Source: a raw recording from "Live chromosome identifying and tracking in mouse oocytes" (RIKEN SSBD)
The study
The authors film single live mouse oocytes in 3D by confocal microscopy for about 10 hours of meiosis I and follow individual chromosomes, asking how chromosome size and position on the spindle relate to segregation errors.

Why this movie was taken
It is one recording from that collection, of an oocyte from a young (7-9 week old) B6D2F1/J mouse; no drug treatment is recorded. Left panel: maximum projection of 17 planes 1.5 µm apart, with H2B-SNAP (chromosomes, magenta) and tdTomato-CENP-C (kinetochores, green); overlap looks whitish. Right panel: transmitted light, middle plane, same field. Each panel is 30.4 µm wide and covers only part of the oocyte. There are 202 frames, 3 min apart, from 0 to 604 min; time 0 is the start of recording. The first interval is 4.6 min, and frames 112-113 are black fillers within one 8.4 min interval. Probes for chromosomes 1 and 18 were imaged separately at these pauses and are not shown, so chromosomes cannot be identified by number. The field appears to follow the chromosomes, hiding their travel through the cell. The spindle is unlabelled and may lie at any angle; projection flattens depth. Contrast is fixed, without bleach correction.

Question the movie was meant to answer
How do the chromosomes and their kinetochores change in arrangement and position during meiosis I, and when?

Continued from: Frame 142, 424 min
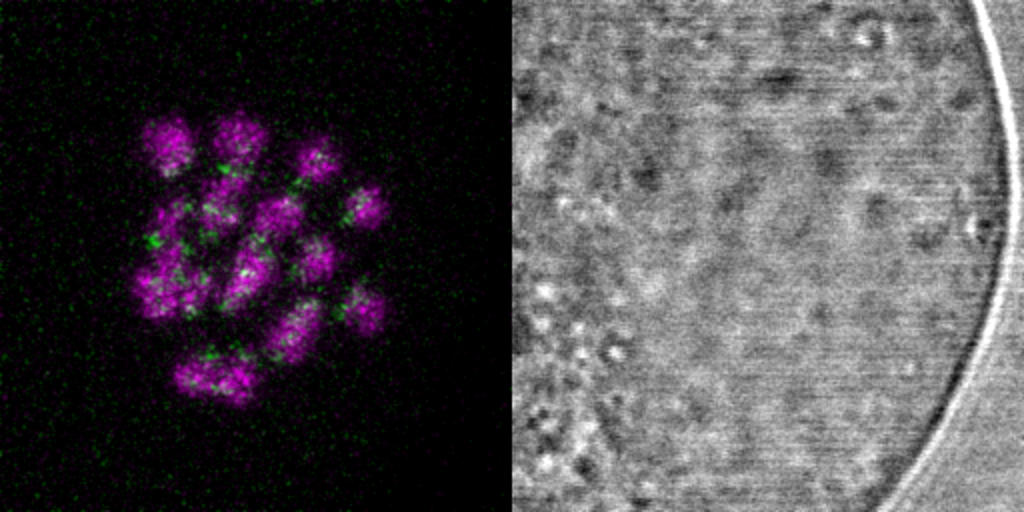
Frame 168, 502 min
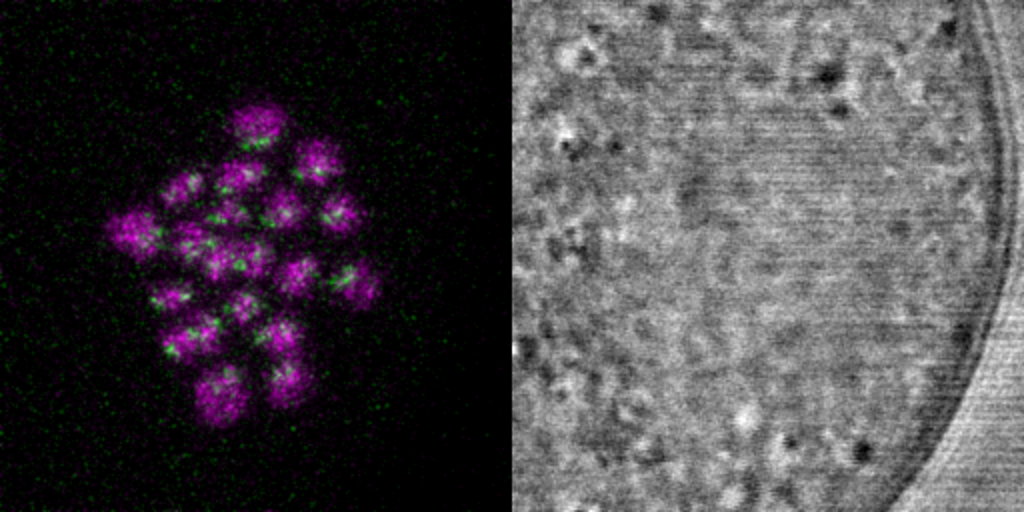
The oocyte now probably holds its bivalents in a metaphase I plate seen nearly face-on. From 451 to 475 min, central bivalents overlap and stretch in parallel with CENP-C often at opposite ends, as expected under two-sided pull. By 490-502 min they shorten in projection and separate, leaving about 19-20 bodies evenly spaced over roughly 16 by 20 µm, many with CENP-C over their bodies. Such uniform rounding fits the spindle axis tilting toward the viewer better than loss of tension, though depth is needed to confirm it. Even spacing is also expected across a metaphase plate, because chromosomes in mouse oocyte spindles repel one another sideways through the microtubule network (PMC11423871).

Several rim bivalents keep CENP-C on the group-facing side. In a face-on plate, bioriented telocentric bivalents can look this way, with arms outward. The largest bodies tend only weakly to sit at the rim, where projected area averages about 10% more than inside. Tilt and overlap affect apparent size, so this does not establish placement by chromosome size.

No homologue sets part, and the group remains about 14 µm from the surface.

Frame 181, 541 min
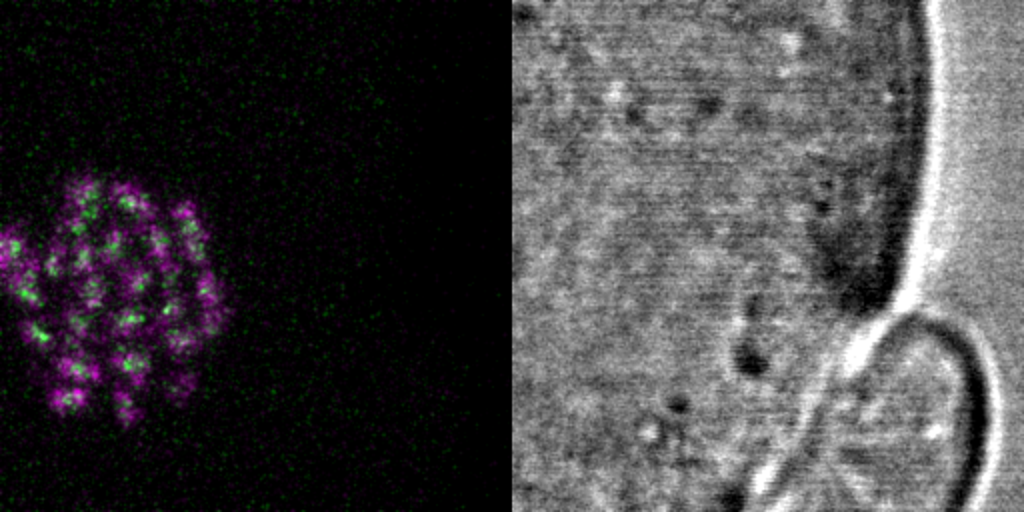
The oocyte has probably entered anaphase I between 532 and 535 min. Until 532 min about 20 bivalents keep their even spacing, as in a stable metaphase plate. By 535 min the projected H2B signal falls by about a quarter, the bodies become smaller and dimmer, some of them slender, and the group shrinks from about 19 to 17 µm along its longer dimension. At 538-541 min about 30 finer bodies can be told apart, many with bright CENP-C, across about 14-16 µm, although the field edge clips the group at 541 min.

This fits separase cutting arm cohesin, with shugoshin protecting the centromeres, so the two homologue sets part along a spindle pointing largely toward the viewer and overlap in projection. The rise in number of bodies supports that overlap and the face-on plate reading. The separation itself lies in depth, so neither complete disjunction nor lagging chromosomes can be judged.

The oocyte surface beside the chromosomes, smooth at 535 min, shows a shallow bulge at 538 min, and by 541 min a rounded lobe adjoins a notch. In other mouse oocytes the surface first protrudes during early anaphase and not before (PMC6168559), so this is probably the start of polar body extrusion. No H2B lies in the lobe. The field jumps at 541 min, possibly in depth too, so the change in shape between these two frames is not reliable.

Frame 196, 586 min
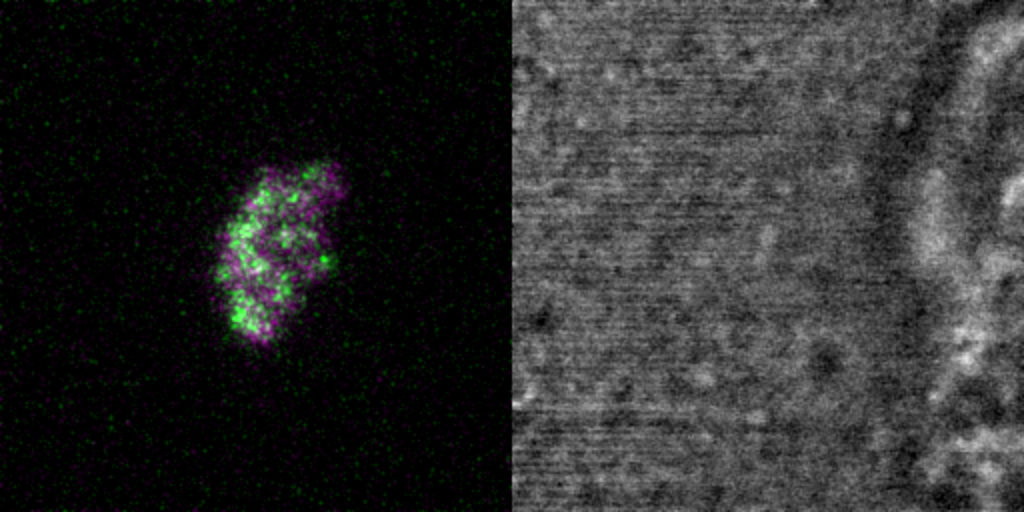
The oocyte is probably finishing anaphase I and packing one set of homologues together. Between 541 and 544 min the projected H2B signal falls by another quarter and the countable bodies drop from about 30 to about 20. This is what would be seen if one of two overlapping sets moved out of the imaged depth, leaving a single set in view. About 20 bodies are still distinct at 547 min. They then crowd into one mass, which shrinks from about 11-12 µm across to about 11 by 7 µm by 571 min and holds that size to 586 min.

Much of the narrowing looks like a turn toward edge-on. The large rounded outline that appears from about 550 min, probably the polar body, overlaps the chromosomes in projection at 553-562 min, then lies beside them from about 565-568 min, on the arm side. The axis joining the two therefore seems to swing from depth toward the image plane, though a shift in focus could contribute.

CENP-C now concentrates along the convex side, away from the polar body, with H2B-labelled arms on the other. This polarity is clearest at 571-577 min and fits kinetochores leading toward a pole while the arms trail, making this the set the oocyte keeps. No H2B is seen inside the polar body outline, so the other set probably lies outside the imaged volume. The chromosomes stay condensed, as expected before meiosis II.

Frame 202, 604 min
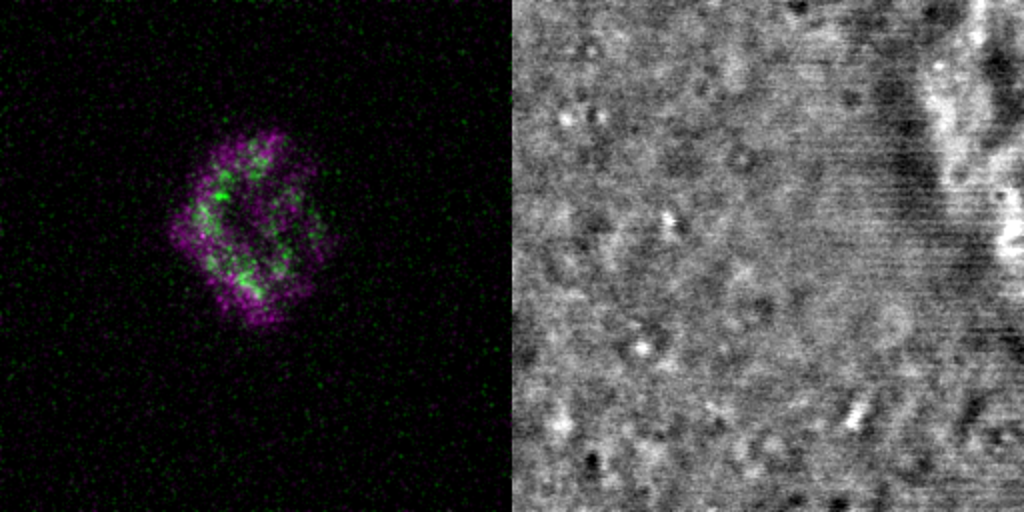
The oocyte's retained chromosome set has opened from a crowded crescent into a ring, which may mark the passage from the end of meiosis I into early prometaphase II. A chromatin-poor centre begins to show at about 592 min and is evident by 598 min. The set reaches about 10 by 12 µm by 604 min, up from about 8 by 11 µm, widening mainly across its short side. CENP-C, which lay along the convex edge, now lines the inside of that edge with a rim of H2B outside it. This resembles the inward kinetochores and outward arms seen early in prometaphase I, and could reflect microtubules reassembling inside the ring. A late-anaphase ring turning toward face-on, with its arms splayed, could look much the same. CENP-C also dims by about a third from 598 to 604 min while H2B barely changes; nothing here shows whether kinetochores lose protein or simply lie deeper. The chromosomes stay condensed, with no sign of a nucleus re-forming.

The granular, rounded region beyond the cell boundary still fits a polar body, but its outline shifts from frame to frame and contains no visible H2B. The recording ends without showing the second chromosome set, so accurate segregation cannot be confirmed.

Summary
The oocyte must attach each pair of linked homologues to opposite spindle poles before separase cuts the cohesin that holds them. It starts with chromatin gathered around a nucleolus that stays sharp to 15 min and is gone by 27 min, as meiosis resumes and bivalents condense. From 51 to 108 min, kinetochores face inward and arms outward, probably around a growing microtubule ball. By 141 min the array lengthens as the spindle probably becomes bipolar, and some bivalents stretch between oppositely placed CENP-C foci. At 147-153 min the array opens into two groups, only one of them clearly stretched. This stretch fades by 177 min and returns by 201-204 min. Congression begins around 222-231 min, and outliers rejoin by about 310 min. The bivalents pack into a probable metaphase plate by 424-502 min. Anaphase I probably starts between 532 and 535 min, about 8.5 h after the nucleolus disappears, and the oocyte surface bulges from 538 min. One set, probably the one the oocyte keeps, compacts by 571 min and opens into a ring by 604 min without decondensing.

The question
The movie answers this partly. It shows the order of changes well: clustered centromeres (0 min), inward-facing kinetochores (51-108 min), CENP-C at opposite ends of stretched bivalents (141 and 201-204 min), gathering (231-310 min), even spacing (424-502 min) and abrupt reorganisation (532-544 min). Biorientation is inferred from CENP-C position, because microtubules are unlabelled. Projection leaves the 424 min array uncertain: rounded bivalents fit a plate facing the viewer, but depth is needed to confirm it. Anaphase timing is well bounded. Two overlapping sets are suggested at 538-541 min by a rise to about 30 bodies, followed by a fall to about 20, but the partner set is never identified directly. Travel through the cell, segregation accuracy and the behaviour of chromosomes 1 and 18 therefore cannot be judged.

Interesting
1. Bivalents lose and regain their shared stretch (147-156, 177 and 201-204 min). Kinetochores may release and recapture microtubules as the oocyte corrects errors, or the spindle may tilt. Confidence is moderate. Measuring distances between homologous kinetochores in 3D, with labelled microtubules and with Aurora B/C inhibited, would test this.

2. A bivalent splits from the group at 153-156 min, and an outlier, probably the same one, stays at its edge or beyond for over 2 h, its CENP-C mostly facing the group (243 min), then returns by about 310 min. Both homologues may be tethered to one pole until one attachment is corrected. The late return is clear, but the attachment is a guess. Pole and microtubule labels, with a checkpoint reporter, would test both this and whether such delays hold back anaphase.

3. The retained set forms a ring with CENP-C inside the H2B rim (604 min), resembling early prometaphase I. Meiosis II spindle assembly may reuse that arrangement, or a late-anaphase ring may be turning. Confidence is low. Longer 3D imaging with tubulin would distinguish them.

